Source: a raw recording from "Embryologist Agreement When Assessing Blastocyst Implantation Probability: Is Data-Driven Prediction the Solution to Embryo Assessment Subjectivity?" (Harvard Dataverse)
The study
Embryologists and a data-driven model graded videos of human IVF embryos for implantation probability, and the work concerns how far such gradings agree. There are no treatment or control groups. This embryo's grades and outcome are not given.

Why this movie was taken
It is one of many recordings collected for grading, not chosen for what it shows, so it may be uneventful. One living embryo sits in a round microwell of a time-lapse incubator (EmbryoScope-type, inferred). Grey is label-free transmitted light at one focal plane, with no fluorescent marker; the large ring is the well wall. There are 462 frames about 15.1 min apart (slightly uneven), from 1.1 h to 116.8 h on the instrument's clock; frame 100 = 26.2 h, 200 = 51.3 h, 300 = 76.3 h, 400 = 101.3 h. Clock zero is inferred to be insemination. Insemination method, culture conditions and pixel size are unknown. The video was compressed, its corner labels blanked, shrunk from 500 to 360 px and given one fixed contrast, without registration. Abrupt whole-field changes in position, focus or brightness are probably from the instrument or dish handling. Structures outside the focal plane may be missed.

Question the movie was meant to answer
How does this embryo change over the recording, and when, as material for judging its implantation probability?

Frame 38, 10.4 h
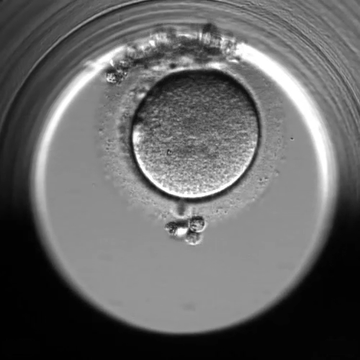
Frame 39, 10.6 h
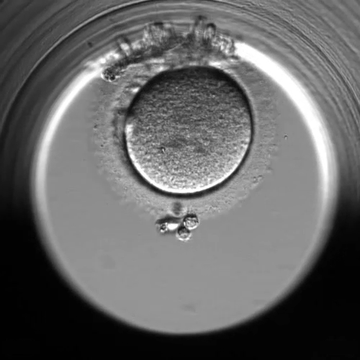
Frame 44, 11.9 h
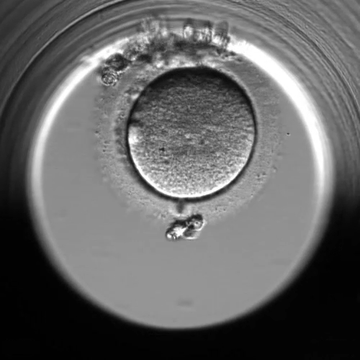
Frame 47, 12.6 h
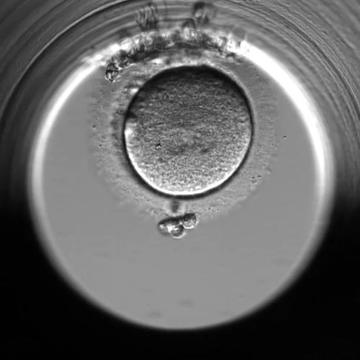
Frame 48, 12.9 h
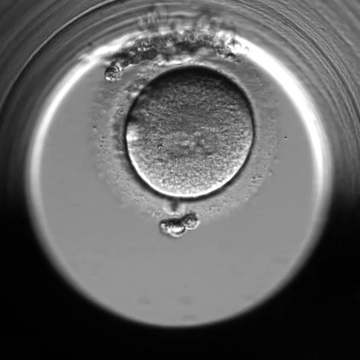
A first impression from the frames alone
A cytoplasmic inclusion drifts from mid-cytoplasm to the cortex while the pronuclei occupy the centre, then seems to lie deeper again once cleavage starts. Frames: at 7.6 to 10.4 h the inclusion lies roughly a third of an egg diameter in from the edge. By eye it is closer at 14.2 and 17.4 h, clearly peripheral at 20.9 h, and almost at the cortex at 24.2 h after the pronuclei fade. At 27.5 h a similar inclusion lies well inside the dividing cytoplasm. The bright spot at the egg's edge keeps about the same position, so simple rotation of the whole egg in the image plane does not explain the drift. The notes use the inclusion only as a landmark. Established knowledge: zygotes move pronuclei and organelles along microtubules and actin. Inference: the inclusion may be a natural tracer of an outward counterflow, of displacement by growing pronuclei, or of exclusion from organelle-rich central cytoplasm, with mixing when the cortex becomes turbulent.

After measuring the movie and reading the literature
Specks inside human zygotes drift outward before dividing
In a just-fertilized human egg, one small speck moved from mid-depth to just under the egg surface over about 17 hours before the first division; in a second egg the specks as a group shifted outward, in a third one of two specks clearly did, and a fourth had none that could be followed.

What would settle the mechanism could not be tested: there are no focal stacks, no labelled cytoskeleton and no unfertilized eggs, and the attempt to see bulk flow was uninformative. What follows is about position in the image.

In the main egg one dark speck with a bright core can be followed from about 6.5 h to 24 h. It starts about a third of the radius from the centre and ends at nine-tenths. It moves in two phases with a pause as the pronuclei appear, with small reversals, and continues after they fade. The fitted egg radius hardly changes.

Rolling is the chief artefact to fear in a single plane. It would require the speck to start some 45 um out of focus (assumed scale), yet it was already compact at frame 25. But its contrast doubled over time and it was not picked out in most of frames 8-22, so some depth change happened. Compression and circle fitting cannot make a 35 px drift. Cropping and averaging were not involved in the main track; the HCUI_76 figures pool repeated detections over frames.

Three other movies were opened. In HCUI_76 the spots detected in the inner half of the radius fall from more than half to none, and those beyond 0.7 R rise from 9% to 88%. Planted spots show the centre would not have been missed. Against this, short-step tracking was outward in only one of five epochs and inward in another, and individual bodies were not followed throughout. In FURP_608 one body clearly moved outward (0.50 to 0.81 R); the other went in and then out, and may have had no net gain. ISLI_394 has no persistent speck. The three eggs do not share a clock.

Pushing by pronuclei is unlikely: drift starts before they are seen, and their volume is too small (hand estimate). Exclusion from the organelle-rich centre and bulk flow are about equally good. The mechanism and the identity of the specks are untested.

The return inward at first division probably happens, swept by cortical withdrawal and furrowing, but identity across frames 101-104 is unproven.

The deposit record says nothing about this; the paper could not be read. The nearest paper opened describes halo granules gathering centrally and then moving back to the cortex. What remains is the tracking of discrete inclusions and, in one egg, an emptied centre. Mature human oocytes hold residual lysosomes centrally, while mouse actin drives large droplets inward. This is a real drift in the main egg, with limited replication and no established cause.

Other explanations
1. Whole-egg rolling. Against: a rigid body ending at ~59 px but starting at ~25 px would have begun ~53 px (~45 um, assumed scale) out of the equatorial plane, yet it was visible as a compact body from frame 25. HCUI_76's change from mid-egg to an outer ring is hard to get by rolling. For: contrast doubled and focus changed, and there is no focal stack. ~7% as main cause.
2. In-plane rotation or field drift. Against: radius is measured from a per-frame egg fit and the edge spot is stable in 12 of 15 samples. ~1%.
3. Push by growing pronuclei. Against: drift starts at ~7 h, before pronuclei are seen at ~12-13 h, pauses when they appear, and continues after they fade. By hand, two 14 px pronuclei displace a shell at 32 px by ~2 px against ~28 px seen. ~3%.
4. Bulk flow, including granules returning to the cortex as the halo fades (PMC8620661). Not excluded. Texture correlation peaked at zero shift, as compression texture also would. Early dispersal in HCUI_76, and FURP_608's clear margin persisting by eye, fit the halo return less well. ~40%.
5. Random diffusion. Against: a uniform spread leaves 29% within 0.5 R, HCUI_76 ends at 0%. With a single body in the main movie it is excluded only by the steady drift. ~3%.
6. Different bodies entering and leaving the focal plane. Unlikely in the main movie (tracked each frame); real for HCUI_76, where individuals were not linked. ~10% there.

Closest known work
Nearest: PMC8620661 (opened), 902 human embryos in EmbryoScope+; granules move to the centre (halo) and then 'began to move back to the cortex'. Same: human zygote, time-lapse, outward granule movement. Left as new: discrete inclusions followed by position, and a population ending near the cortex with an empty centre (one egg). It may still be the same process.
PMC12361380 (opened): mature human oocytes keep residual lysosomes centrally and show autofluorescent refractile bodies. Stops before fertilization.
PMC11913445 (opened): mouse endosome-lysosome assemblies lie under the membrane in mature eggs; peripheral place reached during maturation.
PMC7054987 (opened): oil droplets in mouse oocytes are moved inward by actin activity; opposite direction, meiotic oocytes.
PMC6955588 (opened): refractile, lipofuscin-like bodies in human oocytes and outcome; no movement in passages read.
PMC8713988 (opened): mouse cytoplasm vortices around cytokinesis; no inclusion sorting in passages read.
PMC6814755 (opened): no match for the terms. PMC3455008 not available. PMC7864974 (abstract only): mouse pronuclear migration.

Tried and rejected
Texture correlation for bulk flow: uninformative. Automatic track at frames 94-97 caught the membrane; replaced by eye. Dark-spot detector on FURP_608 and ISLI_394: sparse and confused by nucleolus precursors; FURP_608 then tracked for two bodies, and frames before 37 were not linked. Short-step linking in HCUI_76 gave outward motion in only one of five epochs, and inward motion in one. Planted-spot recall was only 0.36-0.43 in the pronuclear stage. Unfertilized eggs, focal stacks and the other 139 recordings were not examined.

